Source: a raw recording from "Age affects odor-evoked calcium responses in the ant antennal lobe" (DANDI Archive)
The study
The authors image the antennal lobe of living clonal raider ants (Ooceraea biroi) by volumetric two-photon microscopy during odour delivery, and ask whether odour coding differs between young, nurse-like ants (about two weeks old) and older, forager-like ants (about two months old). Stimuli are five general odorants, two alarm pheromones or paraffin oil solvent.

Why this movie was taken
It is one of many recordings across ages and odours, not chosen for what it shows. An 18-day-old worker received 48% 3-hexanone, a general odorant, triggered from 2.4 to 7.4 s. GCaMP6s is in Orco-positive olfactory sensory neurons, whose axons end in the glomeruli; it brightens when calcium rises. Right antennal lobe; up is lateral, right is anterior. Top row: mean of 4 planes 25-70 µm deep; bottom row: mean of 4 planes 85-130 µm deep. Left: fluorescence; right: change from the mean of the first 3 volumes (dark grey none, brighter a rise, black a fall). 40 volumes, 1.21 s apart, 0-47.18 s; 0.385 µm per pixel. Only 8 of 33 planes are used, so other glomeruli are missed. Depth motion and bleaching are uncorrected; lobe-wide mottling can be depth shift. Contrast is set separately for each row.

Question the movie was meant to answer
Does calcium in the glomeruli change around the odour pulse, and if so where, when and for how long?

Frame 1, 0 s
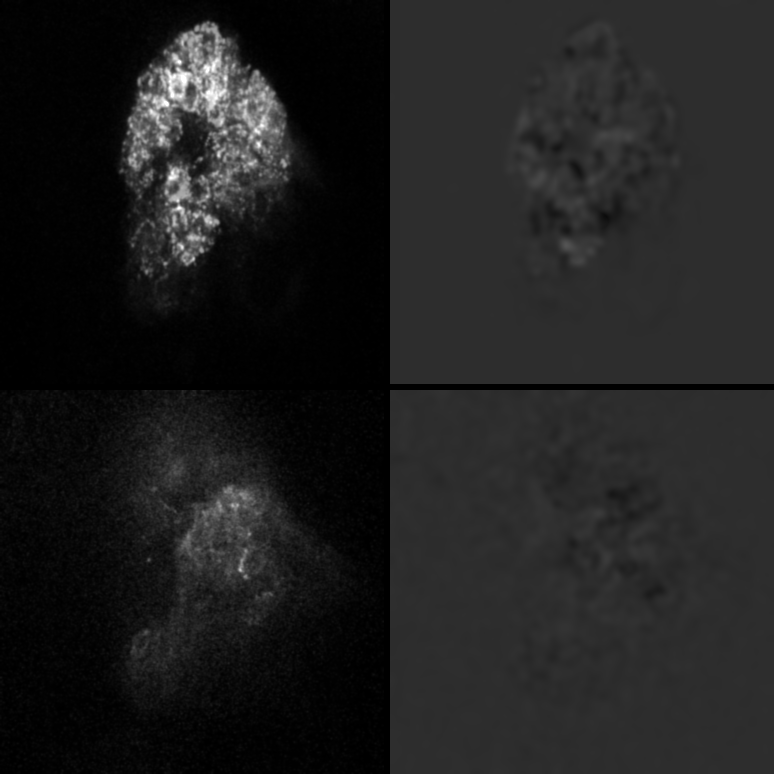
The olfactory sensory neurons are at rest, about 2.4 s before 3-hexanone is triggered. Their cell bodies sit in the antenna. Each typically expresses one odorant receptor with the co-receptor Orco, and axons sharing a receptor are thought to converge on the same glomerulus, where they synapse onto projection neurons and local interneurons. In ants, hundreds of glomeruli arise this way. When odour opens the receptor-Orco channels, spikes travel to the axon terminals and calcium enters through voltage-gated channels, so GCaMP6s here reports the sensory input to each glomerulus, not the lobe's output.

Resting GCaMP6s fluorescence already outlines this anatomy: terminals pack the superficial glomeruli around a dark core, probably central neuropil and tracts with few labelled axons. Deeper, a dimmer anterior cluster contains a bright streak, possibly an axon bundle, and a rim-labelled glomerulus lies posteromedially, consistent with terminals concentrated in its outer shell. Resting brightness also reflects sensor expression, axon density and depth, so it does not rank activity.

Neither depth shows a clear glomerular response. The weak mottling, including a slight rise at the superficial medial tip, fits small movement or noise around a baseline that includes this volume. The pulse will test which glomeruli depart from it, and for how long.

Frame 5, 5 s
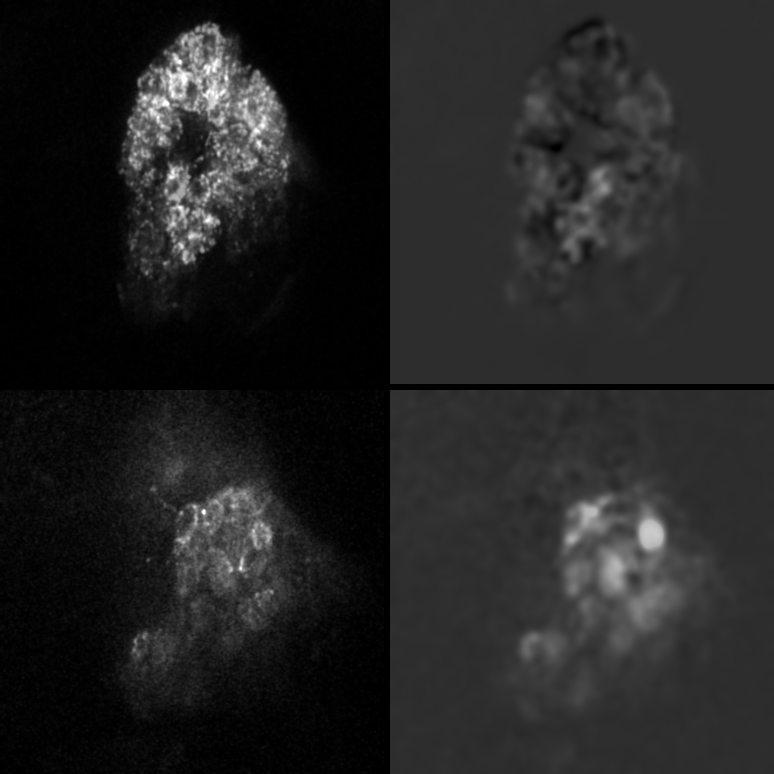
Sensory neurons that detect 3-hexanone are now driving calcium into their terminals in a subset of deep glomeruli while the pulse is still on. Anterolateral, anteromedial and central patches rose faintly in the volume about 1.2 s after the trigger; one volume later the same sites are much stronger and others have joined. That lag probably combines odour travel to the antenna with GCaMP6s's slow rise.

A compact glomerulus at the anterolateral edge of the deep cluster rises most, nearly tripling its resting fluorescence, with rises of roughly 60-100% in central, anteromedial, posterolateral and posteromedial glomeruli. Such breadth probably reflects several receptors responding, since concentrated odour can also recruit low-affinity ones. The posteromedial glomerulus brightens as a partial ring, supporting terminals packed into its outer shell.

Superficial glomeruli still look mixed, but part of the medial strip has gained about a third, beyond its swings of about a tenth before the trigger, so sensory input may be starting there too. The bright streak has changed shape and faint medial tissue has appeared, so some depth shift probably contributes, but growth at the same deep sites favours calcium.

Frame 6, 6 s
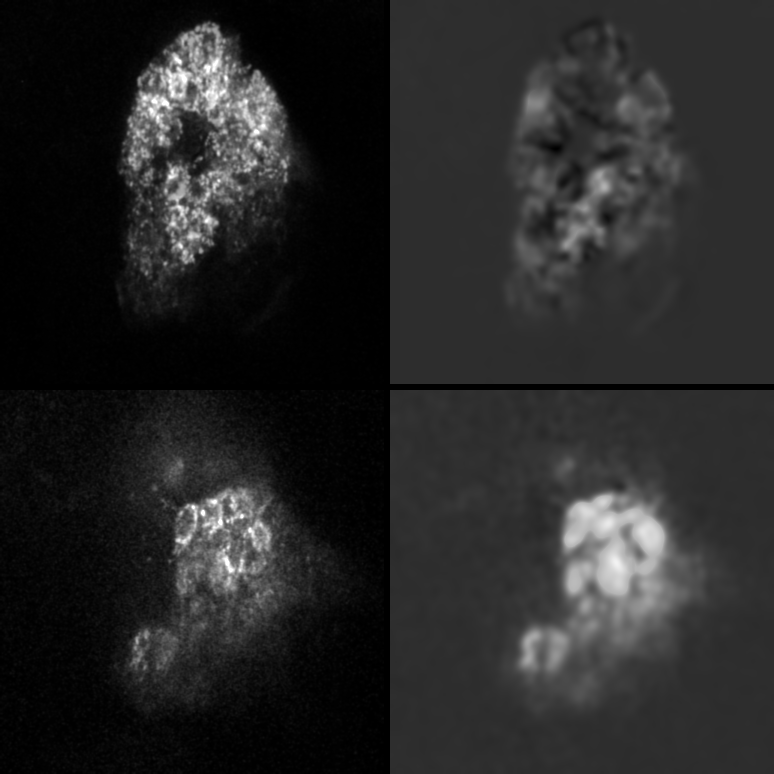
Sensory input to the deep glomeruli is still building, and recruitment has spread across most of the visible cluster while 3-hexanone remains on. The anterolateral glomerulus that led keeps rising, from about 190% to 270% above rest, but the others are catching up: the central one jumps from about 100% to 245%, and the posterolateral and neighbouring glomeruli reach roughly 170-200%. This staggered rise probably reflects receptors of differing affinity: the most sensitive neurons fire strongly first, and others reach high rates as odour accumulates at the antenna. Because the leader has not stopped climbing, presynaptic inhibition need not be invoked to explain the catching up.

Calcium rises in discrete patches separated by narrow, less responsive gaps, and raw fluorescence now outlines several glomerular rims, so the signal follows terminal-rich shells. Posteromedially, the partial ring has become two facing bands, either adjacent glomeruli or one divided shell. Anteromedial tissue, among the first to rise, now gains more slowly.

Superficial glomeruli are joining as well. The posterolateral edge, the medial strip and the posteromedial edge rise by about 35-50%, a patchy gain in step with the deep response, so it is more likely weak sensory input than movement alone.

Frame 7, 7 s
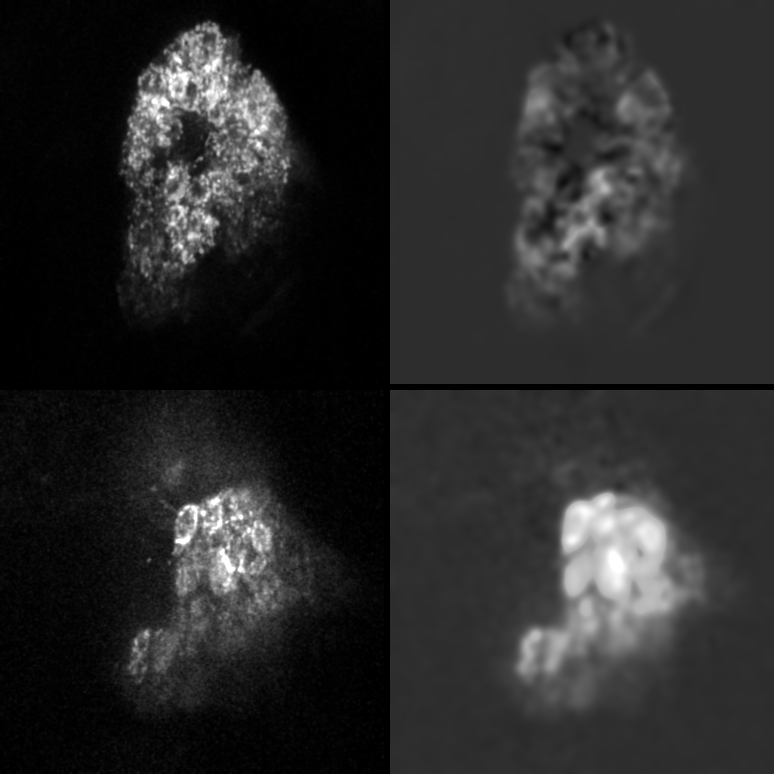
Calcium is still accumulating in the sensory terminals as the 3-hexanone pulse nears its end. The central glomerulus gains further and now holds the strongest rise, about 355% above rest, just ahead of the early anterolateral leader at about 330%. The posterolateral glomerulus brightens to about 280% along a nearly complete terminal-rich rim.

Anteromedial tissue, which began early but lagged a volume ago, climbs from about 130% to 200%, and weaker rises spread toward the posteromedial pair. An early start followed by slower growth suggests that onset alone does not rank receptor sensitivity; GCaMP6s summing continued firing would also lift weaker responses late. Narrow gaps in the cluster are partly filled, by further glomeruli or by blurred light from strong neighbours.

The posteromedial bands gain little and have changed shape slightly, so some movement contributes. The central peak lies several micrometres posterior to the bright streak, so the streak's identity, possibly an axon bundle, remains open. Superficial input strengthens too: the posteromedial edge is about 70% above rest, with rises of about 40-50% in the medial strip and posterolateral edge. Superficial fluorescence averages about 15% above rest while the odour is still on.

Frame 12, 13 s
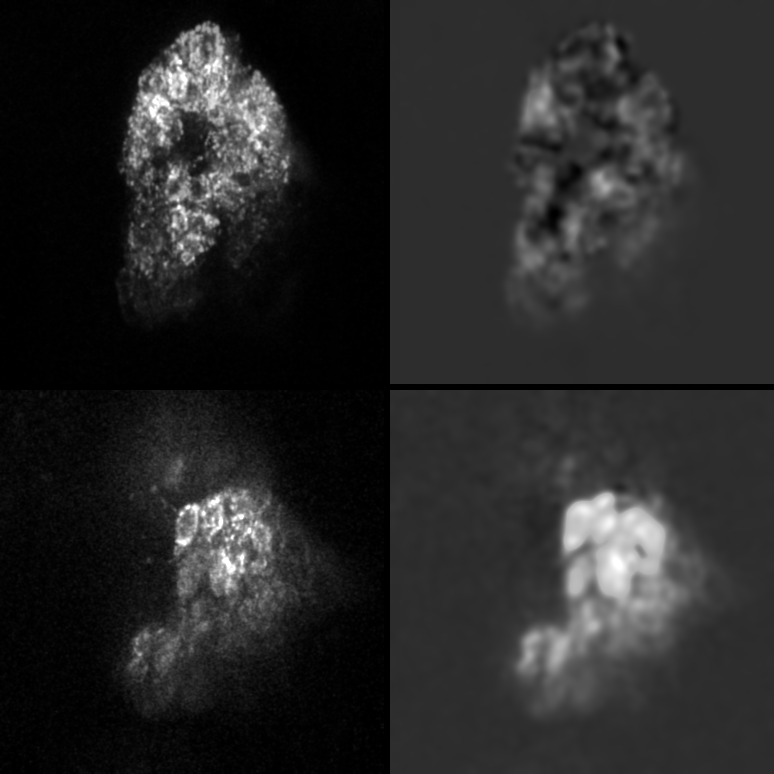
The sensory terminals hold calcium well after the pulse, and only now is their response loosening: 3-hexanone was due to stop at 7.4 s, yet the deep glomeruli kept gaining until about 9.7 s before beginning a slow, uneven decline. The central, posterolateral and anterolateral glomeruli retain about three quarters of their peak rise, while the anteromedial tissue and the glomerulus just posterior to the central one have lost nearly a third or more. Narrow gaps between glomeruli reopen, so part of their earlier filling was probably light from strong neighbours.

GCaMP6s unbinds calcium slowly, but several seconds of near-plateau suggest more, probably firing driven by odour lingering in the airstream or antenna. Calcium released from stores in the terminals could also contribute: in fly sensory terminals a 5 s odour recruits such a delayed component (PMC3226658). The posteromedial pair stays elevated.

Superficial input has passed its maximum as well. Averaged across these planes, fluorescence peaked near 18% above rest at about 8.5-11 s and is now falling, while the posteromedial edge doubled before dropping back. That timing follows the odour, although movement still blurs the pattern.

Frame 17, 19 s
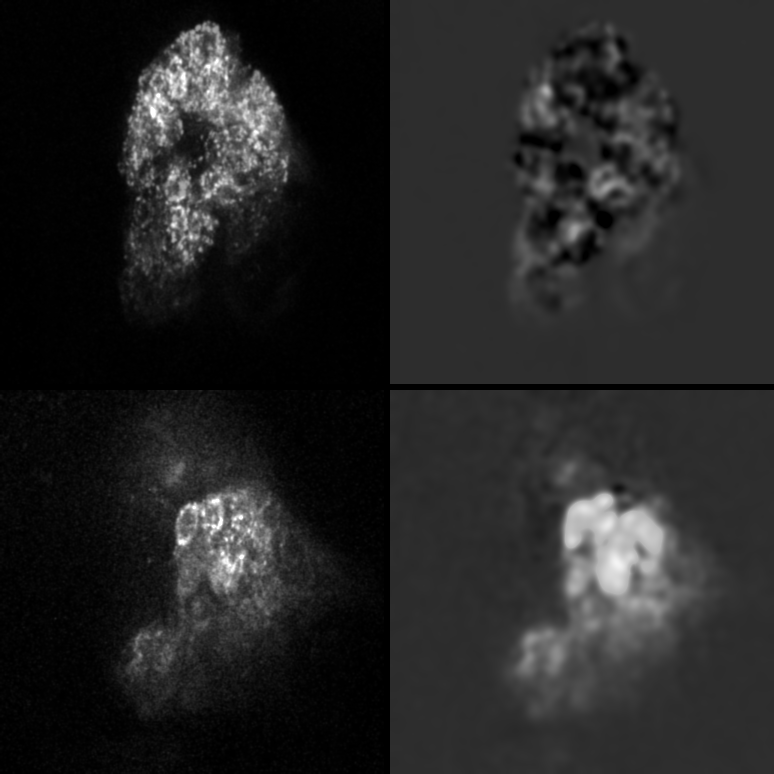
The deep sensory terminals are clearing calcium slowly and unequally nearly 12 s after 3-hexanone was due to stop. The central glomerulus is still about 270% above rest and, with a small glomerulus lateral to it, keeps 70% or more of its peak. The anterolateral and posterolateral glomeruli remain strongly raised, near 200%, but have lost about two fifths of their peak, the same share as the anteromedial tissue, the posteromedial pair and the glomerulus posterior to the central one. Those weaker sites look faded mainly because they started lower. Gaps between glomeruli widen, and the posterolateral response is breaking open along its medial side.

Clearance thus looks similar in most glomeruli, with two slower exceptions. Such persistence exceeds what GCaMP6s unbinding should readily explain, so lingering odour, prolonged firing, store release or slow calcium extrusion probably contributes.

The superficial response is ending sooner on average. Fluorescence there has returned to its starting level, with rises of about 30-40% surviving in posterolateral, medial and posteromedial patches beside deepening falls. Tissue movement, perhaps with bleaching, fits those falls better than odour-driven inhibition.

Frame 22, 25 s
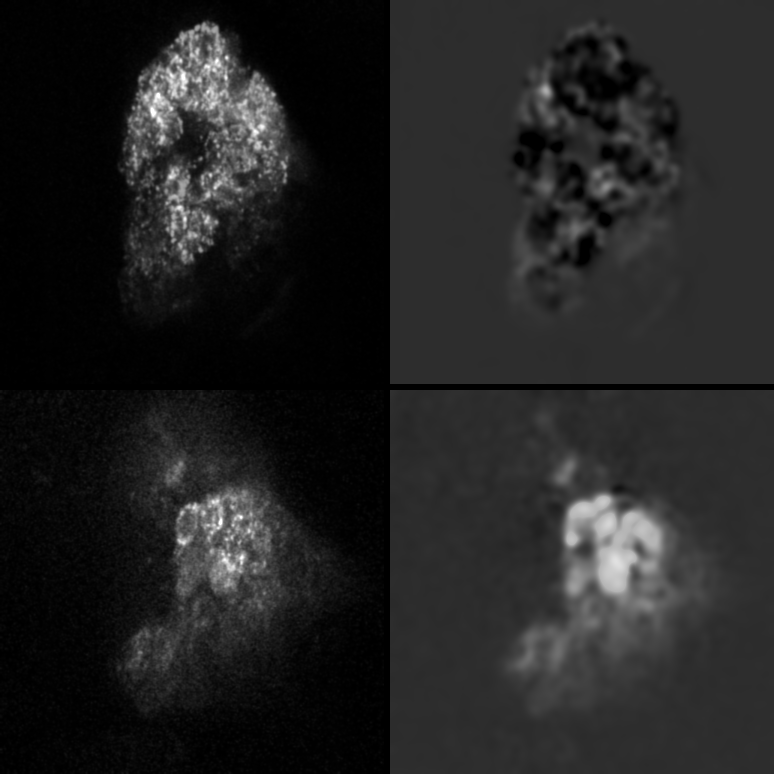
Calcium keeps falling in the deep glomeruli about 18 s after 3-hexanone was due to stop, yet none has returned to baseline. The posterolateral response thins to an arc and the anterolateral one separates into lobes, as expected if the remaining signal sits in terminal-rich shells and blurred light from neighbours shrinks. The central glomerulus keeps the strongest rise, about 215% above rest, against roughly 130-150% in the anterolateral and posterolateral ones. It and the small glomerulus lateral to it retain more than half of their peak, whereas the anterolateral and posterolateral glomeruli, although they peaked higher than that lateral neighbour, have lost about 60%, much like the weak responders. Persistence therefore follows neither peak strength nor onset order. Receptor type may set it, if some receptors still detect residual odour, or terminals may differ in calcium extrusion.

The posteromedial pair and anteromedial tissue fade further. An anteromedial ring sharpens for one volume and a small lateral spot comes and goes, probably through slight depth movement rather than new firing. Superficial patches that rose with the odour keep weak residues, while lateral and posterior tissue around them darkens gradually. Drift or bleaching fits that darkening, though weak inhibition cannot be excluded.

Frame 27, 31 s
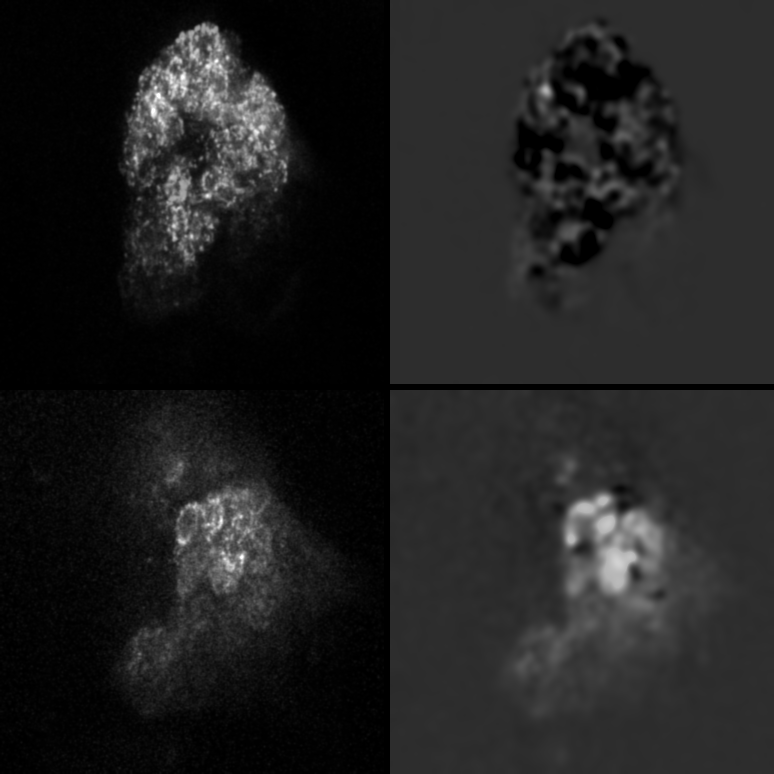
Calcium keeps draining from the deep sensory terminals about 24 s after 3-hexanone was due to stop, and the glomeruli are separating by how fast they clear. The central glomerulus and its small lateral neighbour keep 40-50% of their peak rise. The anterolateral leader has dropped to a moderate, patchy rise, about 27% of its peak. The posterolateral glomerulus has fallen as far overall, although its arc stays bright because the centre empties faster than the rim. The posteromedial pair is nearer baseline. The first responder therefore shows no extra persistence, which counts against its simply holding the most sensitive neurons: as odour thins, those should be the last to fall silent. Stronger adaptation, presynaptic inhibition or faster calcium extrusion in its terminals could explain early onset without long persistence.

Small gaps beside the central glomerulus and inside the posterolateral arc now fall below their starting level. The gap beside the central glomerulus lies where the bright streak was at rest, so slight displacement probably explains it better than inhibition, especially since the small lateral spot still flickers between volumes. Superficial falls deepen without an odour-locked pattern, again favouring drift or bleaching.

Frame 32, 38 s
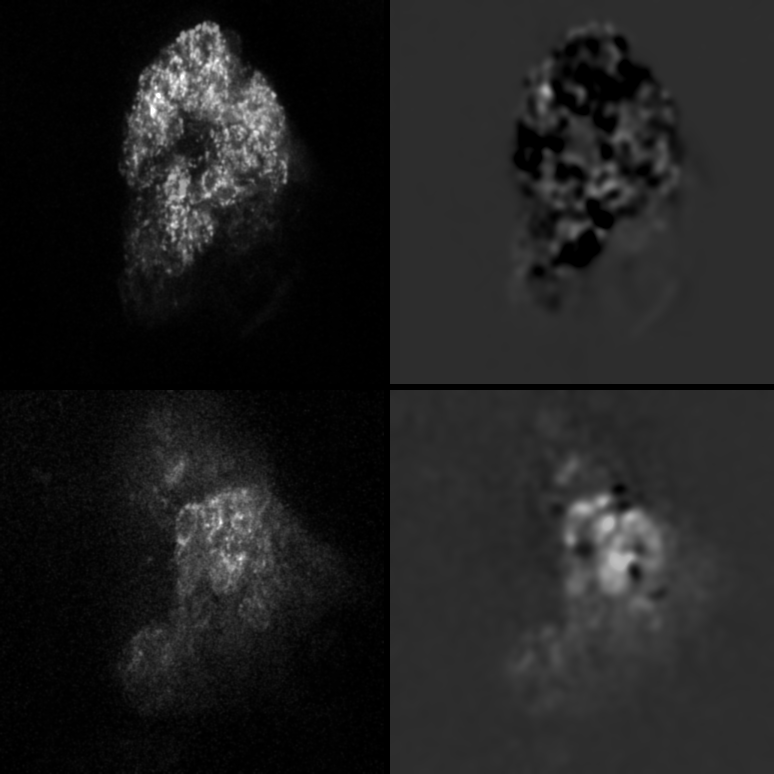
Calcium continues to drain from the deep terminals, yet about 30 s after 3-hexanone was due to stop they remain above baseline. The central glomerulus still leads at about 110% above rest, but its rise shrinks to a smaller core and the posterolateral arc thins and dims, while the anterolateral glomerulus now shows as a ring around a dim centre, consistent with terminals in its shell. In absolute terms the responses are converging, because the largest has the most to lose: central, anterolateral and posterolateral glomeruli have each shed roughly 30% of what remained 6 s ago. Such proportional loss is what passive clearance at similar rates would give, and it tempers my last note: the slower early decline of the central glomerulus may reflect longer-lasting input rather than a different clearance mechanism.

The glomerulus posterior to the central one and the posteromedial pair fade to weak rises. The decline is gradual, with no second surge, so fresh odour input seems unlikely. The small lateral spot brightens for about two volumes, then fades while the main responders keep declining; depth movement still explains this best. Superficial falls persist without odour timing.

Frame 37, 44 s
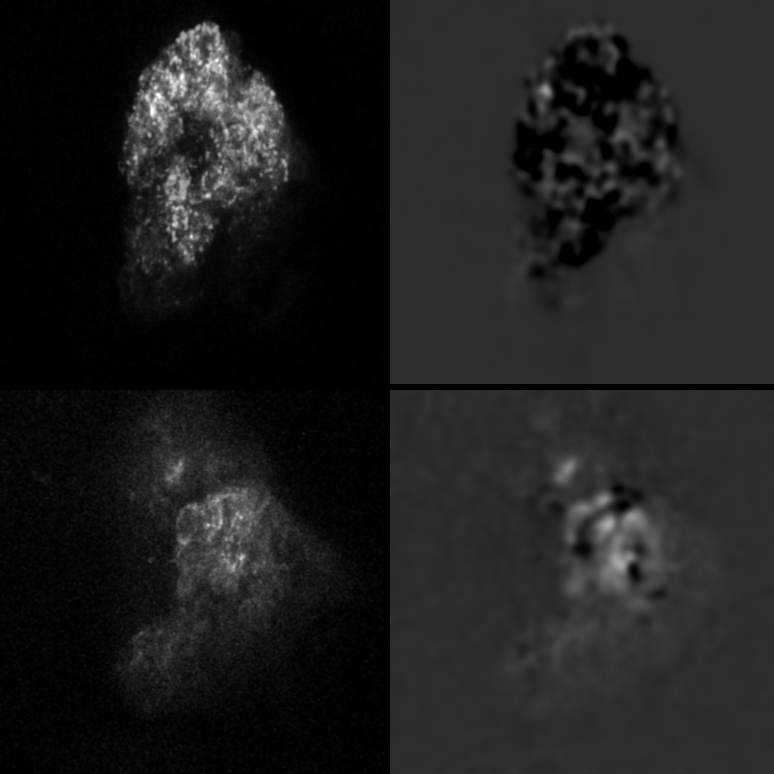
Sensory input to the deep lobe is fading toward its end: about 36 s after 3-hexanone was due to stop, the terminals have lost most of their extra calcium, but the cluster is not fully back to baseline. The central glomerulus loses most in absolute terms and no longer stands clearly above its small lateral neighbour; both are still about 70% above rest. The posterolateral arc thins, having lost about half of what remained 6 s ago, and the anterolateral ring falls to about 40% above rest. This continued convergence fits calcium extrusion and GCaMP6s unbinding after firing has largely ended, although weak firing to residual odour remains possible.

What remains lies in thin rims beside patches below their starting level. Such paired rises and falls are expected if rim-labelled glomeruli have shifted slightly, so displacement shapes the residue. Averaged over whole glomeruli, however, the strongest responders stay above rest, so some calcium probably persists.

The posteromedial pair is nearly flat. The small lateral spot waxes and wanes twice without the main responders following, again favouring depth movement. Superficial falls widen medially without odour timing, as drift or bleaching would produce.

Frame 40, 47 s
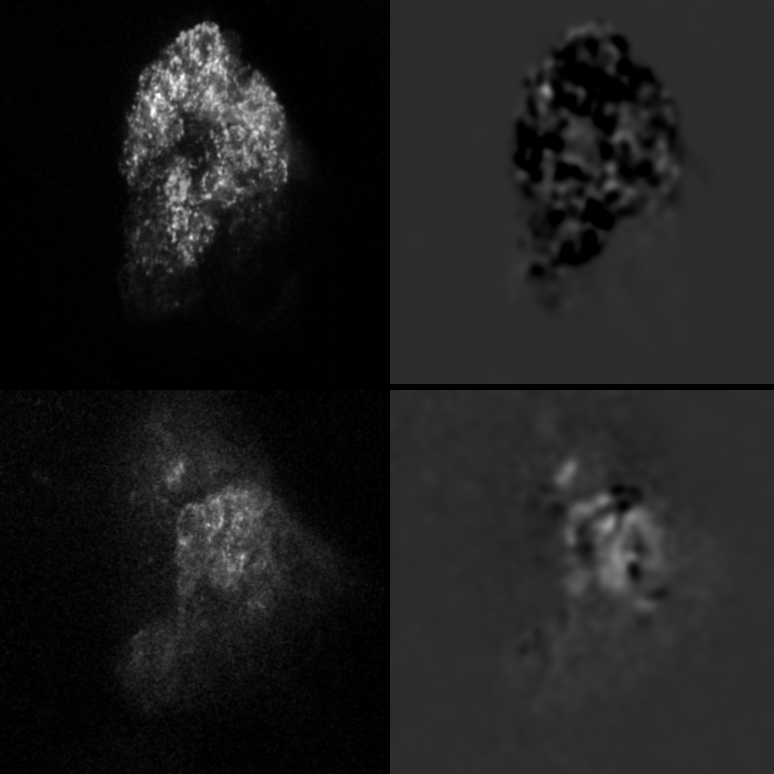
The deep sensory terminals are close to a steady state about 40 s after 3-hexanone was due to stop. The central glomerulus dims slightly more, but the posterolateral arc and anterolateral ring barely change. Weak rises and their neighbouring falls keep nearly the same shape, which points to a lasting tissue displacement. Displacement is probably not the whole residue: whole glomeruli still average about 25-65% above rest in the main cluster while superficial fluorescence has sunk about 17% below its start, so a little calcium probably remains, although a depth shift cannot be excluded. A faint anteromedial patch brightens for one volume and recedes, so it is not renewed firing. The small lateral spot now varies less. Superficial falls also persist without odour timing.

Overall, 3-hexanone raised calcium in deep glomeruli within a few seconds of the trigger, peaked about 2 s after the scheduled offset, and declined over tens of seconds. Superficial glomeruli showed a weaker, patchy rise with the same onset that faded on average by about 19 s. One trial without a solvent comparison cannot separate lingering odour from slow calcium clearance, or show an effect of age.

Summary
Orco-positive sensory neurons detect odour in the antenna and carry spikes to glomeruli, where calcium entering their terminals brightens GCaMP6s. The movie therefore shows the lobe's input, not the output of projection neurons. At 0 s no glomerulus showed a clear response. About 1.2 s after the 2.4 s trigger, anterolateral, anteromedial and central deep sites rose faintly, and by 5 s an anterolateral glomerulus led. It kept rising while the central glomerulus caught up and overtook it by 7 s. Superficial medial tissue began rising at 5 s, joined at 6 s by posterolateral and posteromedial patches. Deep calcium peaked at about 9.7 s, 2.3 s after the scheduled offset, then fell slowly; most glomeruli reached half of peak at 21-27 s, and a small one lateral to the central glomerulus at about 30 s. The central glomerulus and this neighbour held calcium longest. Superficial fluorescence peaked at 8.5-11 s, averaging 18% above rest, and was back to its starting level by about 19 s before sinking further, probably through movement or bleaching. At 47 s, weak deep rises beside falls persisted, fitting displaced tissue plus some residual calcium.

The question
The movie answers largely yes. Calcium rises after the trigger in a broad deep cluster: absent at 0 s, strong at 7 s in central, anterolateral and posterolateral glomeruli, weaker posteromedially and anteromedially. The response outlasts the pulse, remaining strong at 19 s and reduced at 38 s; its end is uncertain because displacement contaminates the residue. Superficial glomeruli also respond, more weakly and briefly: medial, posterolateral and posteromedial patches gain about 60-100%. Their rise is not simply blurred deep light, because in raw fluorescence it is larger than the deep one, and its pattern resembles the onset in another 3-hexanone recording of the same ant. Odour specificity is unproven: isopropanol excites much of the same deep cluster in this ant, no solvent trial or odour measurement was compared, and only 8 planes are sampled.

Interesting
1. The strongest deep glomeruli stay raised about 30 s after the scheduled offset, and other 3-hexanone recordings also decay over tens of seconds. Odour may linger, neurons may keep firing, or terminals may extrude calcium slowly. Store release is another candidate: in fly sensory terminals a 5 s odour recruits a delayed store-dependent component and responses last about 40-90 s (PMC3226658). I am confident of persistence to 38 s, less so later. Photoionisation measurements of odour, antennal recordings and blocking store release would separate these.

2. Onset, peak and persistence do not line up. The anterolateral glomerulus led yet lost calcium as fast as weak responders, while the central one and its smaller lateral neighbour kept a larger share. Receptor sensitivity, adaptation or clearance could differ between glomeruli. I am moderately confident, since neighbours share blurred light. A concentration series with all 33 planes segmented and motion-corrected would test it.

3. A small lateral spot in the deep planes flickers from before the trigger, is brightest at 42 s and does not follow the pulse. A structure moving through the imaged depth is likeliest. Yet tissue at the same place more than doubled its brightness around the isopropanol pulse in this ant, so it may be a glomerulus with other tuning. Confidence in late activity here is low. Repeated odour and solvent trials with a calcium-insensitive reference fluorophore would decide.

